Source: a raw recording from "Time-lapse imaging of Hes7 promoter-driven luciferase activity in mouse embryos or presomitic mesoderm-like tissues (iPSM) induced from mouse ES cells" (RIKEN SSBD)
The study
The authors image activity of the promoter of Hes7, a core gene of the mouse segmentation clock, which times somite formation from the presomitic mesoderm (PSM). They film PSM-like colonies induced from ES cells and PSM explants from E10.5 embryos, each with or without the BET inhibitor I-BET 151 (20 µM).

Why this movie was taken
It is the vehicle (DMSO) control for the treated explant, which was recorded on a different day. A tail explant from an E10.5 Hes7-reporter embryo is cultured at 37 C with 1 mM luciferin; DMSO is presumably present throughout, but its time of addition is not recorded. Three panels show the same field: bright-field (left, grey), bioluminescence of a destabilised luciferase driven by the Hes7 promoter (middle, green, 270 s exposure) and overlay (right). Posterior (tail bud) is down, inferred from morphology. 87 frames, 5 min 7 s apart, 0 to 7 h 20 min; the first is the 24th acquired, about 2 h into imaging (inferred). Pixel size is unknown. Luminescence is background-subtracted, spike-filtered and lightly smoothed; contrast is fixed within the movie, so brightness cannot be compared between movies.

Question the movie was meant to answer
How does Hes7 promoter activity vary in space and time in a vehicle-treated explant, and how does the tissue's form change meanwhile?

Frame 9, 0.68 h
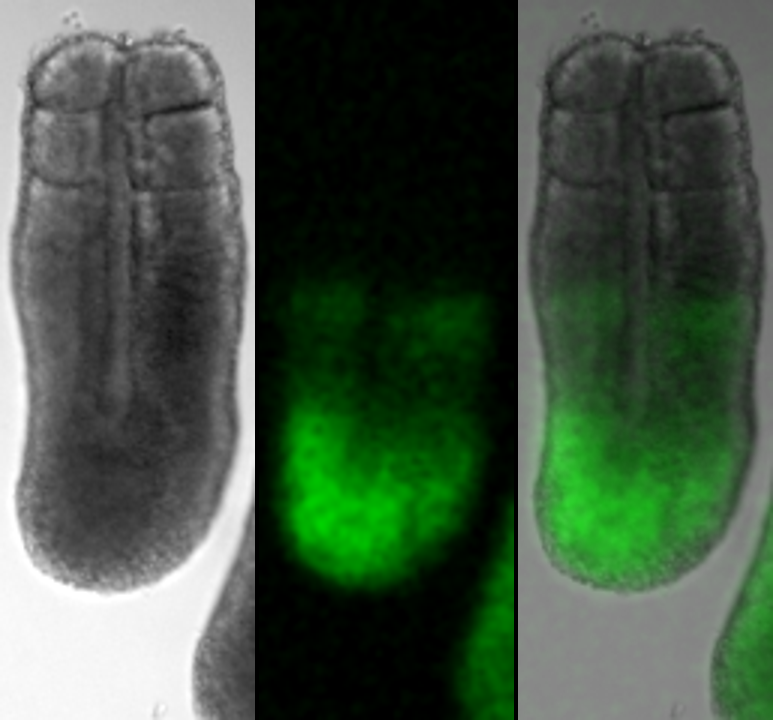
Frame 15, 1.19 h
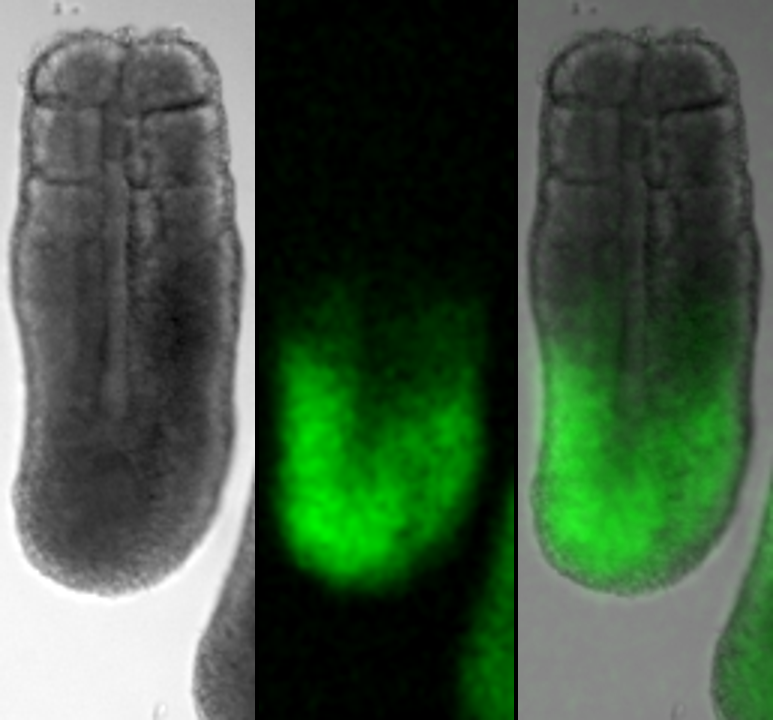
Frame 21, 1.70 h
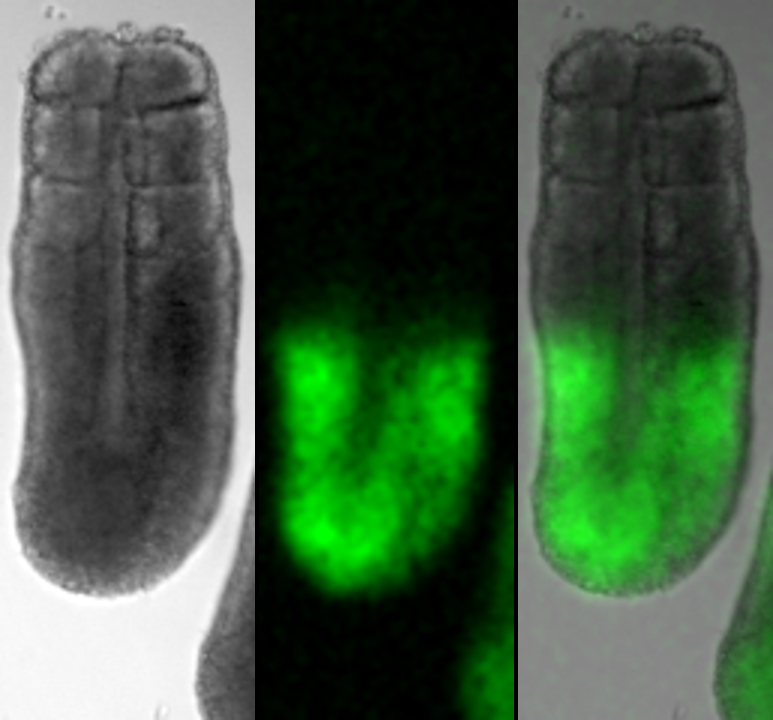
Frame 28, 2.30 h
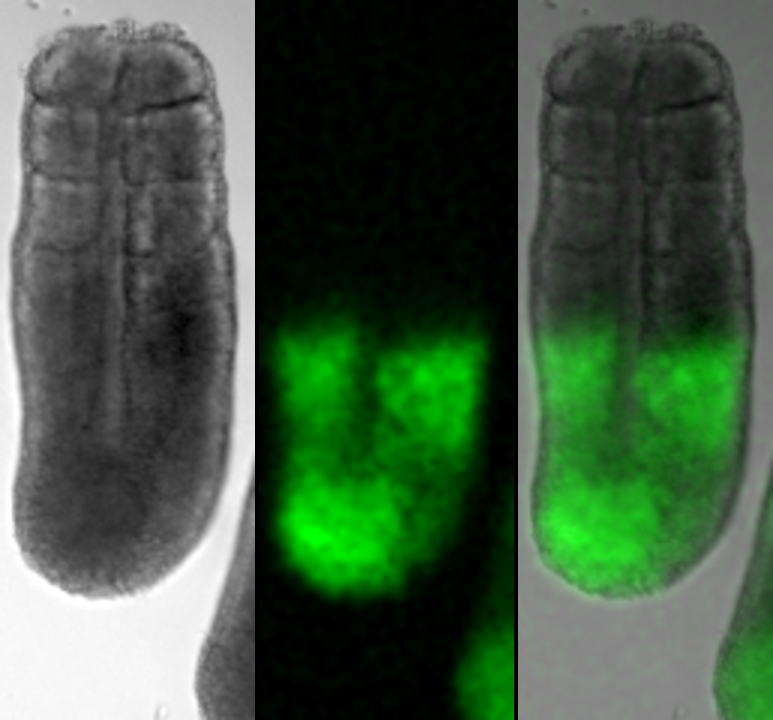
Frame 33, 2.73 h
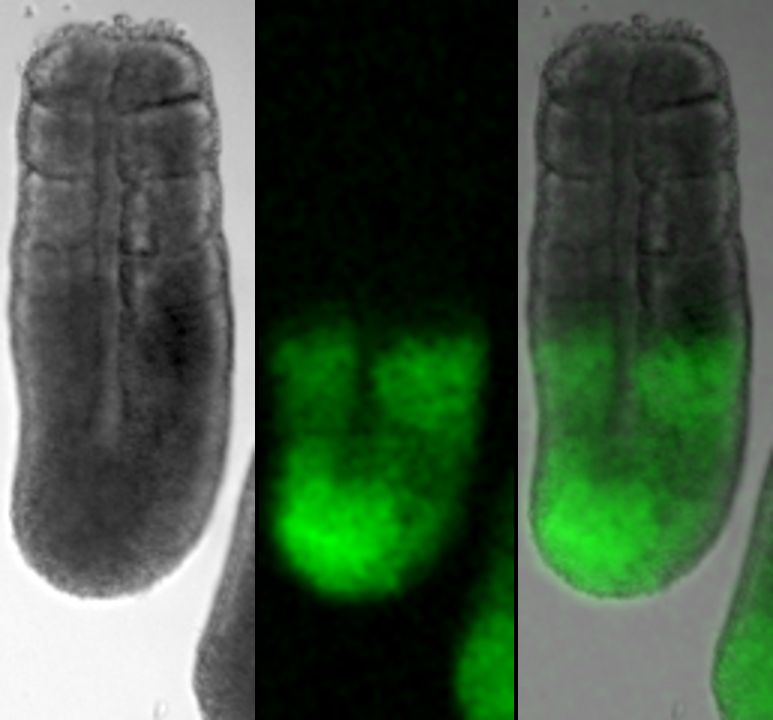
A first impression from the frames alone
Waves travel less each cycle, and the third is closer to a standing pulse. Seen: the first wave's leading front climbs far up the strip between about 0 and 2 h. The second climbs a little less from about 2.7 to 4.2 h. The third is already near its stopping level by 6.05 h, and then forms bands mainly because tissue behind it dims. By eye, the third front covers roughly half or less of the first front's distance. Established: apparent wave travel reflects the phase gradient along the PSM. Inference: the phase difference across the PSM may be shrinking along with the tissue, so cells fire more nearly together. This goes beyond the shortening already noted, because the style of the wave changes as well as its end point.

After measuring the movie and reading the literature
Clock waves travel less as mouse tail shrinks
In one cultured mouse tail each of three waves of clock-gene (Hes7) activity stops closer to the tail tip than the last; the third still sweeps forward rather than flashing in place, and whether its head-to-tail delay has shrunk depends on how it is measured.

Waves of Hes7 activity start near the mouse tail bud and stop where the next somite will form. The first reader saw three successive waves in this control explant travel less and less, and proposed that the third is closer to a standing pulse because the phase difference across the tissue is shrinking.

Shorter travel is real, in both strips of the one explant. Measured from the moving tail tip, the fronts stop at about 282, 238 and 206 px on the left and 280, 226 and 192 px on the right. Beyond about 110 px the waves cover 160, 120 and 90 px on the left and 160, 120 and at least 80 px on the right.

The description of the third wave is not right. At 6.05 h it is at about 155 px left and 110-120 px right, and goes on to about 200 and at least 190 px. Tissue ahead brightens while tissue behind dims, and the kymographs show an oblique stripe. A zero-lag pulse is excluded in both strips: the fitted lag is 20-32 frames per PSM length, and synthetic zero-lag waves return zero.

Whether the phase difference has shrunk is unresolved. Trough timing changes little (33.1 to 33.6 frames left, 29.0 to 26.9 right). A pulse fit that handles overlap and truncation gives lower values for wave 3 than wave 2 in both strips: ratios 0.82-0.91 left and 0.58-0.68 right. Upstrokes also fall, and the right trough lag falls to 21.7 with a higher front threshold. Against a trend, wave 1 has no larger lag than wave 2 in either strip, and the right posterior trough lag is 9 frames both times.

The excerpt could contribute: it starts after wave 1 has begun and ends while the right third wave is still moving. This is also a widefield projection of a thick, curved tail with 270 s exposures; a roll or bend could foreshorten one strip, which may matter for the left-right difference. Projection is unlikely to make three fronts stop successively closer to the tip in both strips. Background reduction and smoothing were applied before deposit.

There is no replicate. The I-BET explant shows one broad pulse and is only a contrast. The source paper says that control Hes7 activity propagates as waves and its Fig. 7K caption includes phase. Progressively shorter travel in cultured mouse PSM is stated by Tsiairis and Aulehla, and length-scaling of phase is summarised by Juul et al.. What is seen is therefore ordinary; a falling total lag in the third wave is possible but rests on one truncated wave in one explant.

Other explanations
(1) Total phase difference really falls in wave 3 (first reader's reading), about 30%. For: a check ratios below 1 in both strips; upstroke lag per length L 35.6->31.2, R 30.3->25.4, and at the higher threshold L 35.5->27.0, R 29.0->20.1; trough lag R 29.0->21.7 at that threshold, L 31.9->30.2. In a synthetic constant-lag wave the upstroke measure rose 29.8->36.2, so these falls are if anything understated. Left posterior PEAK lag tip to s=140 is 16 frames in wave 2 and 6 in wave 3. Against: troughs nearly unchanged in other normalisations; right trough lag s=60-140 is 9 frames both times; no fall from wave 1 to 2; right wave 3 peaks at about frame 82 of 87.
(2) Strict scaling of phase with length, about 35%. For: troughs. Against: a check and upstrokes.
(3) Constant gradient per pixel, total lag falling only with length, about 25%. For: left lag 15.1->14.3, 14.4->14.5, 14.8->15.6 frames/100 px. Against: right 15->10-12; trough lag at constant length rises 28.1->37.4 left, 34.8->37.4 right.
(4) Standing-pulse look as visibility effect: a short, dimmer, truncated wave 3 (left maxima ~150 vs ~220); about 70% as a contributor.
(5) Drift alone: rejected, since the reach falls 76-88 px measured from the tip. Saturation: unlikely.

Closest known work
Nearest: PMC4752819 (Tsiairis & Aulehla 2016; opened): 'Every successive wave traveled progressively smaller distances as the area swept by waves progressively shrank', said to recall intact 2D explants (Lauschke 2013) and to result from lack of further growth. Same: shrinking travel in cultured mouse PSM. Differs: reaggregates; here a whole tail and a Hes7-luciferase reporter. Left as new: only a new format, plus an unresolved fall in the third wave's lag.
PMC6769302 (Juul et al. 2019; opened): summarises Lauschke 2013 - velocity depends on mPSM length and about 2pi of phase spans the PSM; scaling of phase with length is the key observation. Wave 2 here (34-36 frames against a 31-32 frame period) agrees; wave 3 may fall below it. Lauschke 2013 itself was not found in the search and not opened.
PMC5497808 (Jorg et al. 2015; opened): zebrafish, number of waves in the PSM falls as it shortens, so phase does not simply scale. A precedent for rival 1, in another species with several waves.
PMC11165719 (opened): model of mouse waves and explants; passages read give no cycle-by-cycle travel.
PMC5869006: the source (opened).

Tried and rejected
My first draft concluded that the phase gradient scales unchanged; the pulse fit does not support that and the claim is withdrawn. Lab-frame straight kymographs: confounded by growth. Fixed-threshold travel: depends on dimming. Trough and upstroke timing: in synthetic data troughs under-report a third-wave change (true 30, 15, 0 gave 31.9, 23.6, 15.5) and upstrokes are biased at the ends (wave 1 low, wave 3 high). Truncation as the excuse for the low right-hand lag: weak, because the synthetic fit with a cut third wave recovers its lag, although real pulses need not be Gaussian. Posterior peaks: broad and poorly dated. The border normalisation uses lengths read by eye.

